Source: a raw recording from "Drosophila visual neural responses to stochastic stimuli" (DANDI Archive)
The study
The authors altered ion channel expression in single cell types of the fly motion-detection circuit, to ask how the timing of excitatory and inhibitory inputs relates to the speed tuning of the direction-selective T4 (light edges) and T5 (dark edges) neurons. T4 receives excitation from Mi1 and Tm3 and inhibition from Mi4 and the amacrine cell CT1.

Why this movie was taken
Going by its label, it is a genetic control, with the CT1 driver but no manipulation. The optic lobe of a living female Drosophila was imaged by two-photon microscopy (930 nm); T4 and T5 express GCaMP6f, brighter as calcium rises. Left: fluorescence. Right: change from each pixel's 25th percentile in this clip (dF/F, -38.8% black to +421.6% white). The clip covers 0 to 59.69 s in 195 frames, each averaging 4 raw frames (about 0.31 s at the stated 13 Hz; the series header's 3 Hz is taken to be an error), from raw frames 1-780 of 12762. The session included random gratings, but what was shown when is not stored. Frames appear already motion-corrected, so black margins and jumps can occur; horizontal stripes or uniform flicker are probably stray stimulus light. Scale and orientation are not recorded.

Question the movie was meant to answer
Where and when, if at all, does calcium change in T4 and T5 neurons of a control fly during a session of visual stimuli?

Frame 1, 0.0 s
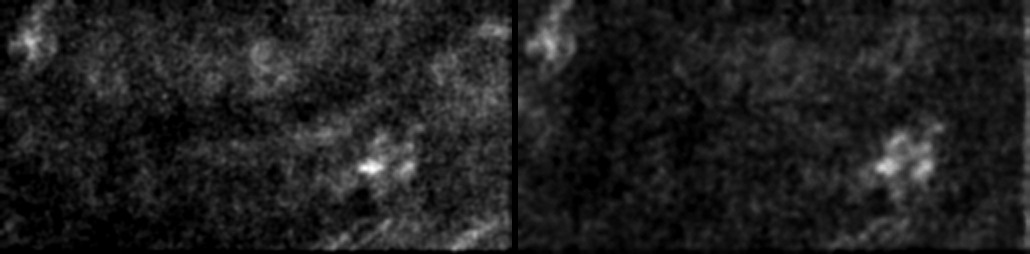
T4 and T5 are the neurons where direction selectivity first appears in the fly's motion pathway. Other work shows that T4 dendrites in the medulla combine Mi1 and Tm3 excitation with spatially offset, delayed inhibition from Mi4 and CT1, so that light edges moving one way drive the cell best. T5 does the equivalent for dark edges in the lobula. Both send axons to the lobula plate, where terminals sort into four layers by preferred direction. Depolarization opens voltage-gated calcium channels, and GCaMP6f reports the calcium, lagging and smoothing the voltage. The study shifts input timing to test its effect on speed tuning; this fly, with an unmanipulated CT1 driver, provides the reference.

At the start, calcium is already raised in two small, separate patches, each well above its own low level in the dF/F map, while the neuropil between them and beside the larger patch stays near baseline. The larger patch is made of several bright spots, probably neighbouring terminals or neurites of a few cells sharing a local input. Because each T4/T5 cell views only a small part of the scene, such confined activity could come from an edge or bar just then over those receptive fields, from a local stimulus, or from spontaneous activity. The stimulus is unknown. The layers cannot be assigned with confidence, and the slanted streaks at the lower edge may not be neural.

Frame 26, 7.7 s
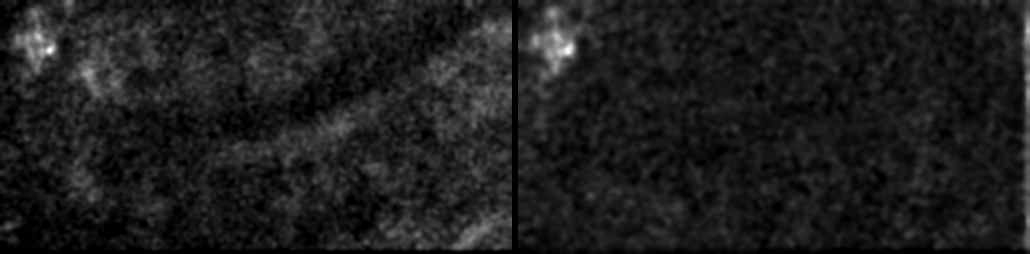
The two active sites turn out to behave differently: one shuts off quickly, while the other stays active. Calcium in the larger cluster returns to baseline by 1.2 s and does not rise again in the frames sampled up to 7.7 s. That would fit T4/T5 neurites repolarizing, their voltage-gated calcium channels closing, and pumps and buffers clearing calcium as GCaMP6f releases it. However, faint structures elsewhere also change after the first frame, so a small shift in the imaged plane may have contributed to the loss.

The smaller patch stays well above its own low level throughout, its bright spots varying slightly. GCaMP6f decays within about a second, so one brief event cannot explain this. Repeated or sustained depolarization is likely, perhaps spontaneous, though tissue displacement relative to later frames could also keep dF/F high. The remaining neuropil shows no clear response, so no broad motion drive is evident here.

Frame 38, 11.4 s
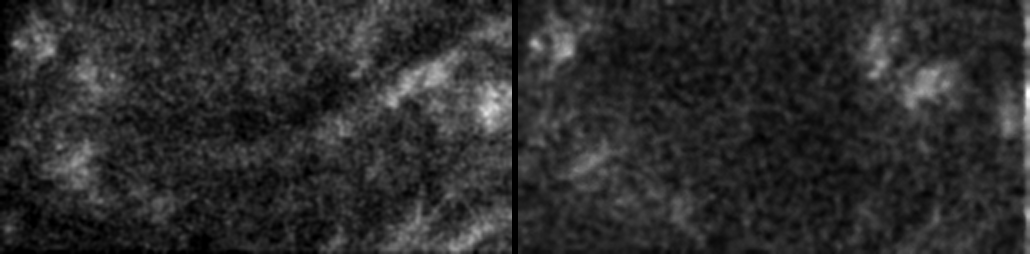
A group of T4/T5 neurites on one side of the field becomes active together, the first clear multi-site response in this clip. By 8.9 s calcium has begun to rise in a rounded patch and in one stretch of the thin curved band beside it. By 9.5 s both are stronger, a patch across the dark gap has joined, and a fine process near the band stands out. The rest of the band stays near baseline, so input probably reached only a few neighbouring columns, whose dendrites or axon terminals lie in several places.

Calcium stays raised for over 2 s, longer than GCaMP6f decay from one brief event, so depolarization was probably renewed. The sites then diverge: the rounded patch weakens by 11.1 s and recovers at 11.4 s, while the band dims slightly. A new, obliquely stretched patch appears on the opposite side at 11.4 s, as drive reaches other columns. The persistent patch has weakened since 7.7 s. Activity also builds within this interval in other control flies of the study, which favours a timed visual stimulus over spontaneous firing, although some plane shift may add to the changes here.

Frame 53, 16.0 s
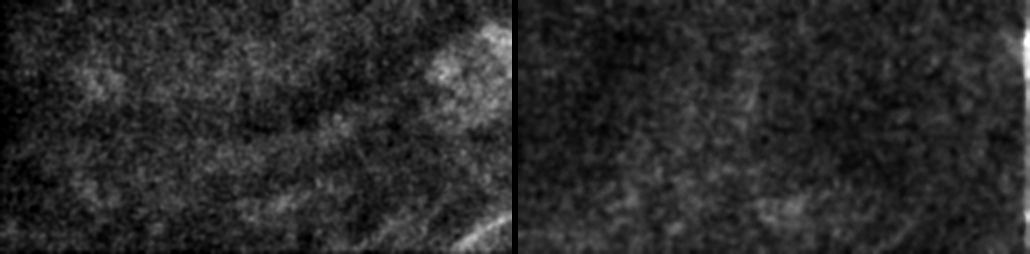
A wave of T4/T5 activity crosses the neuropil on the far side of the curved band, running toward the rounded neuropil. The patch that lit at 11.4 s is its start. Calcium then peaks in a compact cluster at 11.7 s, a row of spots at 12.0–12.3 s and another cluster at 12.6–12.9 s, and it reaches the rounded neuropil by 13.5 s, each group having been near baseline shortly before. Each site falls to a fraction of its peak within about 0.6 s, as input moves on, calcium channels close and GCaMP6f decays. Because the optic lobe is retinotopic, neighbouring columns excited in turn by a passing edge or bar would produce this. Tissue shift cannot, since the activity crosses most of the field in 2 s while the resting anatomy stays nearly still.

Other control flies show a sweep in the same direction across the field at about this time, so a visual stimulus is the likely cause. The earlier group on the band winds down meanwhile, over 12.0–12.9 s. The neuropil then stays mostly quiet, with only a faint rise near part of the wave's path at 15.4–16.0 s.

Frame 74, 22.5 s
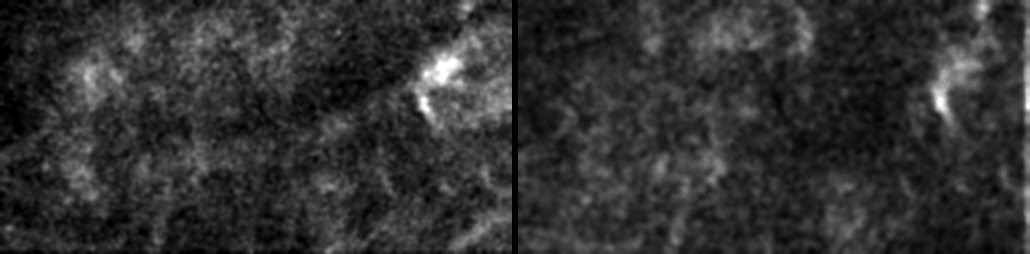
T4/T5 activity returns as a series of local events, ending in a strong response at the margin of the rounded, brightly labelled neuropil. The faint site seen at 16.0 s strengthens and peaks near 18.2 s, when calcium is also raised in a patch across the neuropil and, more weakly, in a stretch between them. By 19.1 s the first site has partly faded, while the opposite patch stays raised and spreads through 22.5 s, which suggests renewed depolarization of a few cells.

The rounded neuropil's margin is near baseline at 20.3 s, rises faintly from 20.9 s and is bright by 22.5 s, its interior changing much less. GCaMP6f can rise faster than this, so excitation probably grew or repeated, opening more voltage-gated calcium channels in a few neurites. However, fine processes also appear nearby from 21.5 s, so a plane shift may contribute. Unlike the earlier wave, these events do not advance from place to place, and visual and spontaneous drive cannot be told apart for them.

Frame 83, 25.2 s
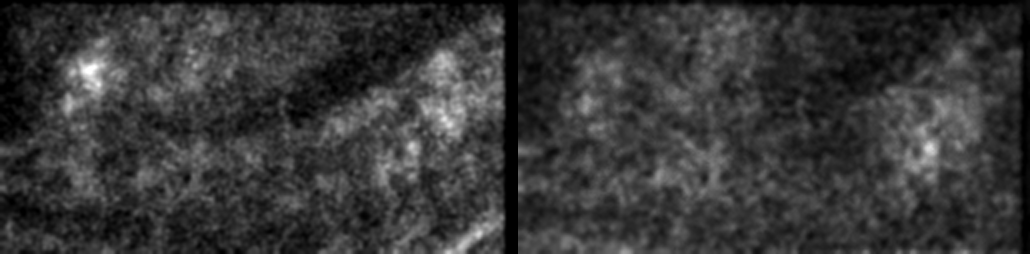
The margin response is brief, and a second, weaker wave of T4/T5 activity then follows the route of the first. Calcium in the margin neurites starts to fall by 22.8 s and is largely cleared by 23.4 s, as GCaMP6f decays once depolarization ends and calcium channels close. The rounded neuropil keeps its outline meanwhile, so a real calcium fall is more likely than tissue leaving the plane. The patch across the dark gap fades over the same seconds.

At 24.0 s calcium rises diffusely near the start of the earlier wave's path, at 24.3 s in a compact spot farther along, at 24.6 s beyond that, and by 24.9–25.2 s in the textured tissue beside the rounded neuropil. Each group rises as the one behind it fades. This is the same order and direction as at 11.4–13.5 s, each place being reached about 12.3 s after the first time, so the same columns were probably driven again by a repeated edge. Activity in another control fly sweeps the same way at this time. The frame edges shift slightly, so small tissue movement may blur the response, but it cannot explain this sequence.

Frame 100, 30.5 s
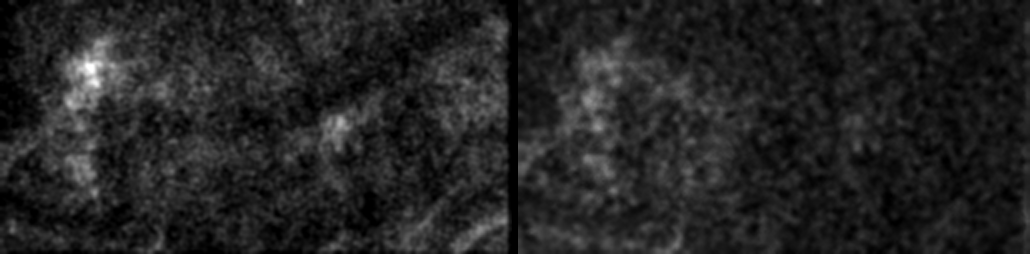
The second wave ends inside the rounded neuropil, and T4/T5 activity then becomes mostly quiet, with one small, late event on the curved band. At 25.5 s calcium leaves the textured tissue beside the rounded neuropil and two compact spots inside it become bright, probably terminals or neurites of the next columns. They fade at 25.8 s and are largely gone by 26.2 s, about the pace of GCaMP6f decay. The first wave ended in the same place at 13.5 s.

On the opposite side, the bright cluster and the neuropil around it stay modestly above their low level throughout, and a string of spots extending from the cluster stands out by 30.5 s. Renewed calcium entry into a few neurites could do this. However, the rise is diffuse and slow, so focus drift probably contributes.

At 29.5 s a compact spot brightens on the band, still visible but weaker in dF/F at 30.5 s. Being this confined, it probably reflects local depolarization of one or a few neurites. The slanted streak at the lower edge, seen through about 29 s, is more likely a structure crossing focus.

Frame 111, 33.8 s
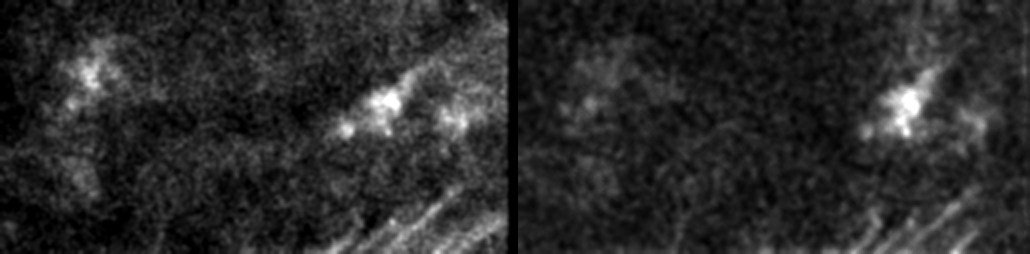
T4/T5 neurites on the curved band respond twice, first weakly and then much more strongly at a neighbouring site. The spot seen at 29.5 s strengthens at 30.8–31.1 s and is nearly gone by 32.0 s, so a few neurites were probably depolarized briefly and then cleared their calcium. After about a second of quiet, calcium jumps between 33.2 and 33.8 s in a bright cluster on the stretch of band nearer the rounded neuropil, with a weaker rise in part of that neuropil across the dark gap. These regions also rose together at 8.9–9.5 s. The pairing could mean that the same cells' dendrites and terminals, or columns sharing an input, are active in both, but the arbors cannot be traced here.

The slanted streaks at the lower edge also change sharply from 32.6 s, so tissue movement may inflate this response. The opposite cluster holds its position while its modest rise fades, its lower string most clearly, which argues against a shift of the whole field.

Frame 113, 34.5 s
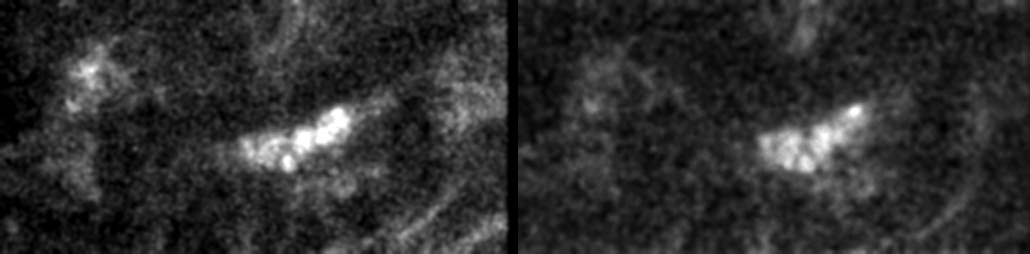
Calcium activity sweeps along the curved band, as T4/T5 neurites are driven one group after another. At 33.8 s the bright cluster sits nearest the rounded neuropil. By 34.2 s the active stretch has moved away from it and lengthened, and by 34.5 s it has moved farther, into neurites that were near baseline at 33.8 s, while the starting site has almost cleared. Because the optic lobe maps visual space onto neighbouring columns, an edge or bar crossing adjacent receptive fields would produce this, each group depolarizing and then clearing most of its calcium within about half a second. The travel is opposite to that of the two earlier waves on the far side of the band, as expected if the stimulus now moves the other way and drives T4/T5 cells with another preferred direction. Two other control flies show a sweep in the same direction across the field at this time, which makes a spontaneous wave unlikely.

A fainter strip beside the band brightens in step with it and in the same direction, perhaps other arbors of the same columns, while the rounded neuropil's rise drops only partly. The opposite cluster stays in place, arguing against a whole-field shift, but local tissue movement could contribute, since the slanted streaks fade and a curved process appears elsewhere.

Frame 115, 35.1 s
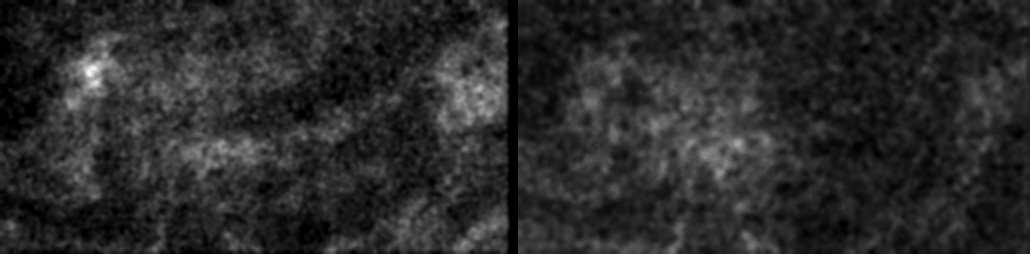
The wave of T4/T5 activity continues along the curved band in the same direction and then weakens and spreads. By 34.8 s calcium has risen in neurites farther from the rounded neuropil that were near baseline at 34.5 s, while the trailing stretch has dropped to a faint glow. By 35.1 s only a weak rise remains around the leading part. Another step in one direction strengthens the case for neighbouring columns being driven in turn by a passing edge, with each group's calcium channels closing and calcium being cleared as input moves on.

The weakening at 35.1 s coincides with a faint, diffuse rise in the neuropil between the band and the opposite cluster, which was near baseline at 34.8 s. This tissue lies ahead of the front, so the rise is probably the wave reaching further neurites that are driven less strongly or lie partly out of the plane. Tissue movement along the depth axis could add to it. The opposite cluster stays in place, with little change.

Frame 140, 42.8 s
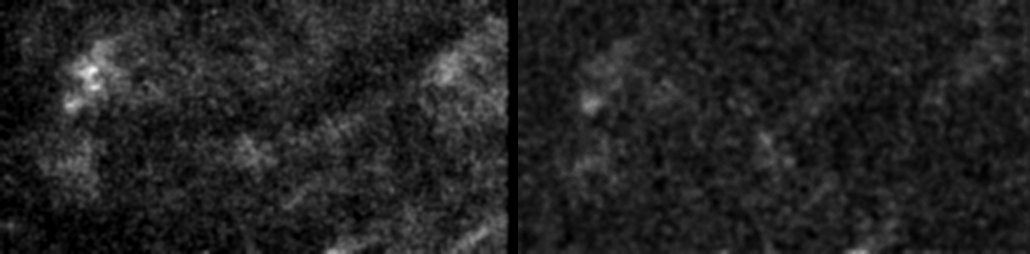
The wave reaches the neuropil around the opposite cluster at 35.4 s, where calcium rises sharply and falls again by 36.0 s, and activity then narrows to a few persistent sites. A compact spot remains on the curved band, where the wave's front had been at 34.8 s. It is bright through about 41 s and then declines gradually, still being visible at 42.8 s. Several seconds exceed GCaMP6f decay from one brief event, so one or a few T4/T5 neurites were probably depolarized repeatedly or continuously, keeping calcium channels opening. Unlike the wave, the activity does not move along the band, so it shows no sign of sequential drive.

A broader patch beside the opposite cluster is raised from 35.4 s, then fades gradually over about 3 s, while a small spot at the cluster's lower end stays active to 42.8 s. These different time courses suggest separate local inputs, though slow focus drift could contribute. The rounded neuropil shows a brief, modest rise near 37.2 s and a faint rise at its upper margin by 42.8 s, but otherwise stays near its low level.

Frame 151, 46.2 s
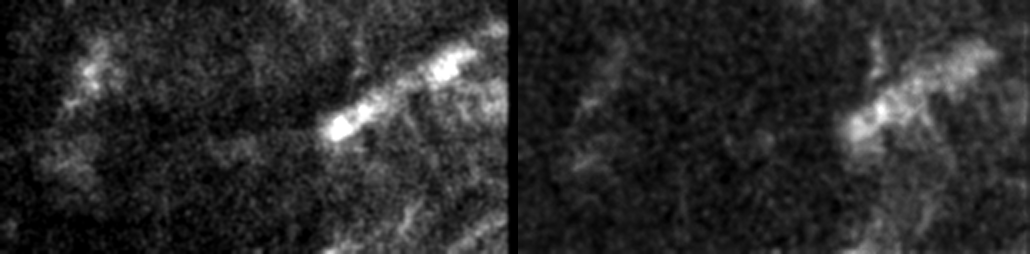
A long stretch of T4/T5 neurites is driven strongly after about 2 s of near quiet. From 43.4 to 44.9 s the persistent band spot fades to near baseline, so its input probably ended. Calcium then rises along the upper margin of the rounded neuropil at 45.5 s, and by 46.2 s it is high from there along the curved band, stopping short of the old spot. The margin leads and the band follows, the same direction as the 33.8–34.8 s wave, and the band stretch reached at 46.2 s was active about 12.3 s earlier. That fits a repeated edge crossing neighbouring columns. The trailing part is still bright while the front advances, but it had peaked only about 0.3 s before, so incomplete GCaMP6f decay can account for it.

Fine processes meeting the band also brighten, perhaps branches of the active cells. The opposite cluster holds its position and dims slightly, arguing against a whole-field drive. However, tissue below the band changes texture too, so local plane movement may add to the response.

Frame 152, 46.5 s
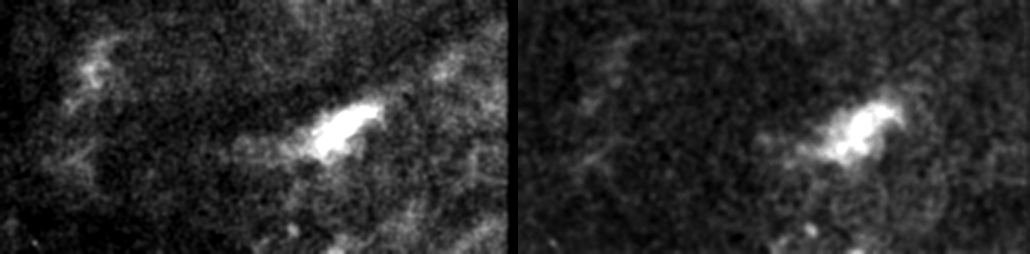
The wave of T4/T5 activity moves on along the curved band and intensifies at its leading end. In about 0.3 s calcium there rises well above its 46.2 s level and spreads beyond the old front, with a fainter extension ahead, while the stretch by the rounded neuropil drops almost to baseline. This is the same direction as at 33.8–34.8 s, and again fits neighbouring columns being excited in turn by a passing edge. The stronger leading response suggests that more neurites were depolarized together, opening more calcium channels.

The loss at the trailing end is faster than elsewhere on the band, the fine processes meeting it vanish and texture below it changes, so local plane movement may exaggerate what is mainly a fall in calcium. The opposite cluster stays in place, which argues against a whole-field sideways shift.

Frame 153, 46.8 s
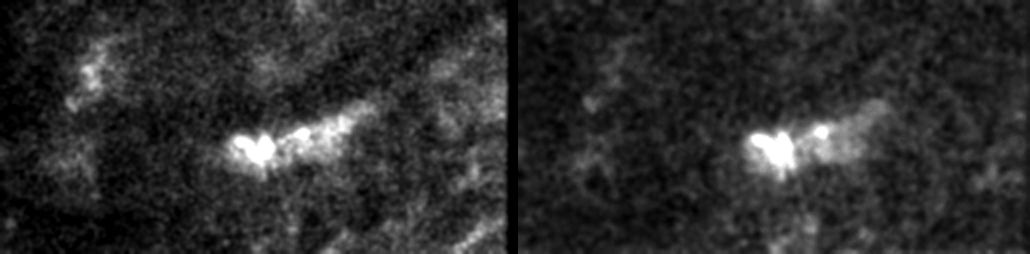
The wave of T4/T5 activity takes another step along the curved band, away from the rounded neuropil. Calcium is now highest in a compact group of neurites that showed only the faint leading extension at 46.5 s, so input has probably reached the next columns and opened their voltage-gated calcium channels. A small spot between the old and new peaks also brightens, perhaps a single strongly driven neurite or terminal.

Behind the front, the stretch that peaked at 46.5 s has dropped sharply but still glows, fading toward the rounded neuropil. This graded wake fits groups excited in turn, the earliest having had longest to clear calcium while GCaMP6f decays. Because the trailing band stays visible and the opposite cluster holds its place, tissue leaving the plane explains this step less well than the last, though texture near the rounded neuropil still changes. The same neurites were active 12.3 s earlier, in the previous wave, and other control flies show a sweep in this direction at nearly the same time, so a repeated moving edge is much likelier than a spontaneous wave.

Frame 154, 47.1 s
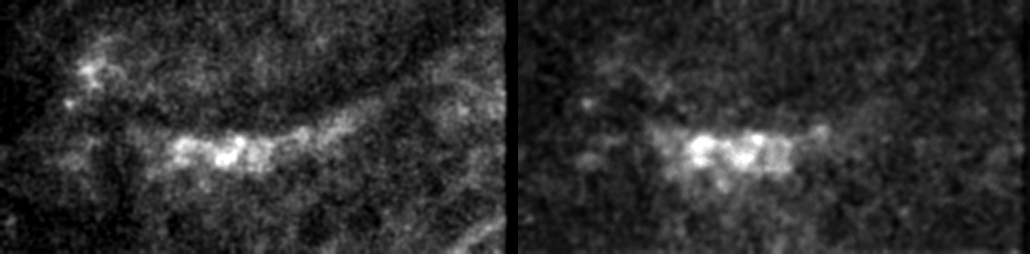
The wave of T4/T5 activity keeps travelling along the curved band, away from the rounded neuropil, and now spreads over more neurites with a lower peak. Calcium has jumped in a new leading group that was near baseline at 46.8 s, and a weaker rise extends ahead of it. A second bright group beside it overlaps the leading edge of the old peak, while the rest of that peak has dropped to a moderate glow and the small trailing spot has dimmed.

This fits the next columns depolarizing while those just passed clear calcium as GCaMP6f decays. The separate bright spots within the front are probably terminals or neurites of individual cells or columns, driven to different degrees. The trailing band stays visible at its resting brightness and the opposite cluster holds its place, so loss of focus cannot easily explain the advance, although texture below the band still changes. A fourth consecutive position in one direction strengthens the case for sequential drive by a visual edge, though the stimulus itself is not recorded in the clip.

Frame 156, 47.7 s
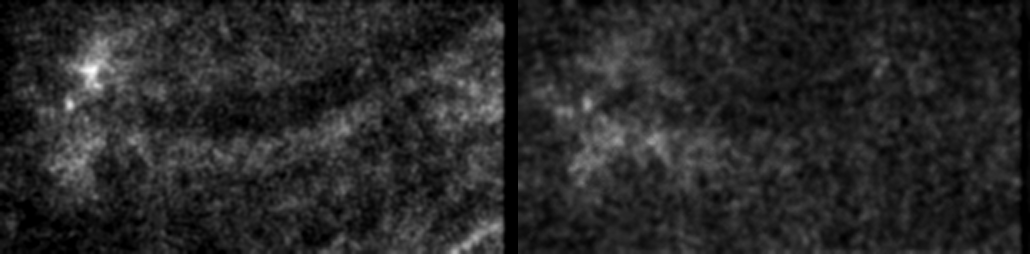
The T4/T5 wave reaches the far end of the curved band and then largely subsides. By 47.4 s calcium is highest in a compact, irregular group of neurites well beyond the 47.1 s front, and a weaker rise appears in the neuropil past the band's end, below the opposite cluster. The stretch just passed glows moderately, in the same graded wake as before. From its start at the rounded neuropil at 45.5 s, the activity has crossed the band in about 2 s, again as expected if an edge drove neighbouring columns in turn.

By 47.7 s the peak is gone, but the far end still glows at about twice its level before the wave, and the neuropil beyond and the opposite cluster are modestly raised. The strongest input has probably moved out of this plane, while some neurites are still being driven or are still clearing calcium. The fall is about as fast as at other sites the wave passed, so GCaMP6f decay can explain it without tissue movement. The resting band and the opposite cluster remain visible in place, and no new front appears.

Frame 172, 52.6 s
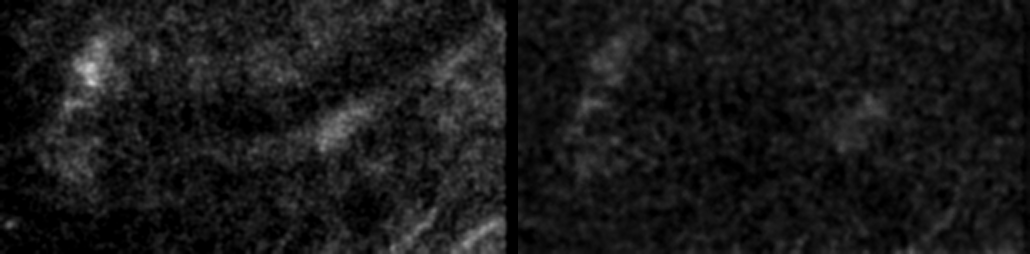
T4/T5 activity after the wave breaks into small local events and then subsides. Calcium stays raised in a row of spots at the far end of the curved band until about 49.5 s, longer than GCaMP6f decay alone would allow, so some neurites there were probably still being driven. Meanwhile two compact spots brighten inside the rounded neuropil from 48.3 s, peak at 48.9 s and are reduced to a diffuse glow by 50.2 s. They are probably terminals or neurites of a few cells, briefly depolarized and then cleared of calcium. They lie in the part of the neuropil where the opposite-running waves ended at 13.5 and 25.5 s, but no wave leads up to them in this plane.

The band stretch where a single spot was active at 29.5–31.1 s shows a weak rise that begins by 49.2 s, is strongest at 49.8 s and remains, varying, at 52.6 s without advancing, so no new wave follows. A thin curved process at the far end is visible at 50.2 s, missing at 51.1 s and back at 51.7 s, while the slanted streaks also vary, which suggests small focus shifts. The opposite cluster holds its place.

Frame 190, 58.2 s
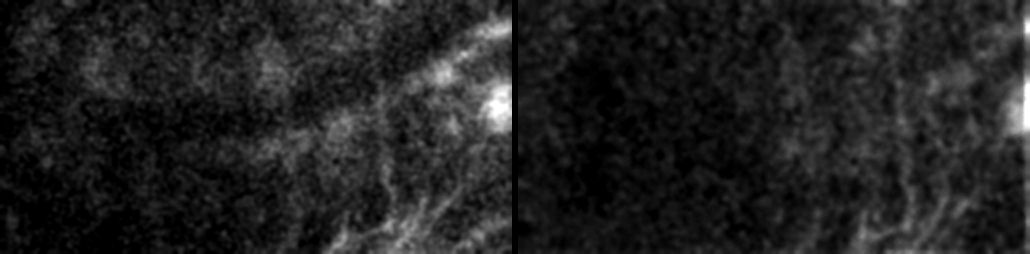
T4/T5 activity stays weak and local until about 56 s, and then returns beside the rounded neuropil. The mid-band stretch keeps a modest calcium rise that varies from 52.6 to 56.3 s without advancing, so a few neurites probably received repeated weak input, or lasting input with no sequential drive. This rise is lost in a broad, faint increase by 57.2 s.

The opposite cluster fades gradually from about 53 s and is barely distinct by 58.2 s. Calcium may be falling there, but the loss of its resting outline suggests it is also leaving the focal plane, so it no longer serves as a fixed reference.

From 57.2 s a patch at the field's edge brightens, more than doubling its fluorescence by 58.2 s, and the band stretch beside it rises too. The same patch and stretch rose together at 8.6–9.5 s, and other control flies also become active at 57.8–58.2 s, so part of this is probably a real response to a timed stimulus. Branching fine processes and a long thin process crossing the band, also seen near 9.5 s, stand out as well. They may be neurites of the active cells, or tissue returning to that earlier plane. The patch's dF/F is inflated where tissue replaces the formerly empty margin.

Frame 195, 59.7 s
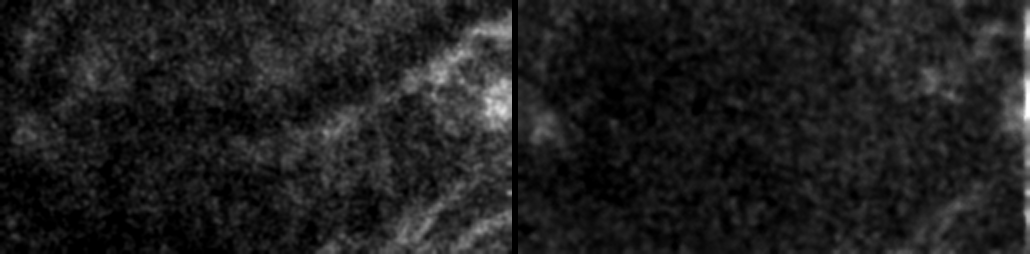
The bright patch at the field's edge behaves like a calcium response, rising and then falling while it stays in roughly the same place. Its fluorescence peaks at 58.5 s, drops by 59.1 s and levels off from 59.4 s, so some T4/T5 neurites there were probably depolarized and then cleared calcium at about the pace of GCaMP6f decay, although its dF/F remains inflated by the formerly empty margin. A nearby cluster on the curved band is brightest at 58.8 s and fades more gently, but this delay is too small to establish sequential drive. As at 9–12 s, the active band stretch stays in one place instead of travelling.

The long thin process crossing the band fades and the branching processes below thin out by 59.4–59.7 s, so the tissue may still be moving in depth, or these neurites are clearing calcium too. A faint patch on the far side of the field appears only in the last frame. It lies close to where the first wave toward the rounded neuropil began at 11.4 s, after a similar response beside that neuropil, so it could be the start of another, but one frame cannot show this.

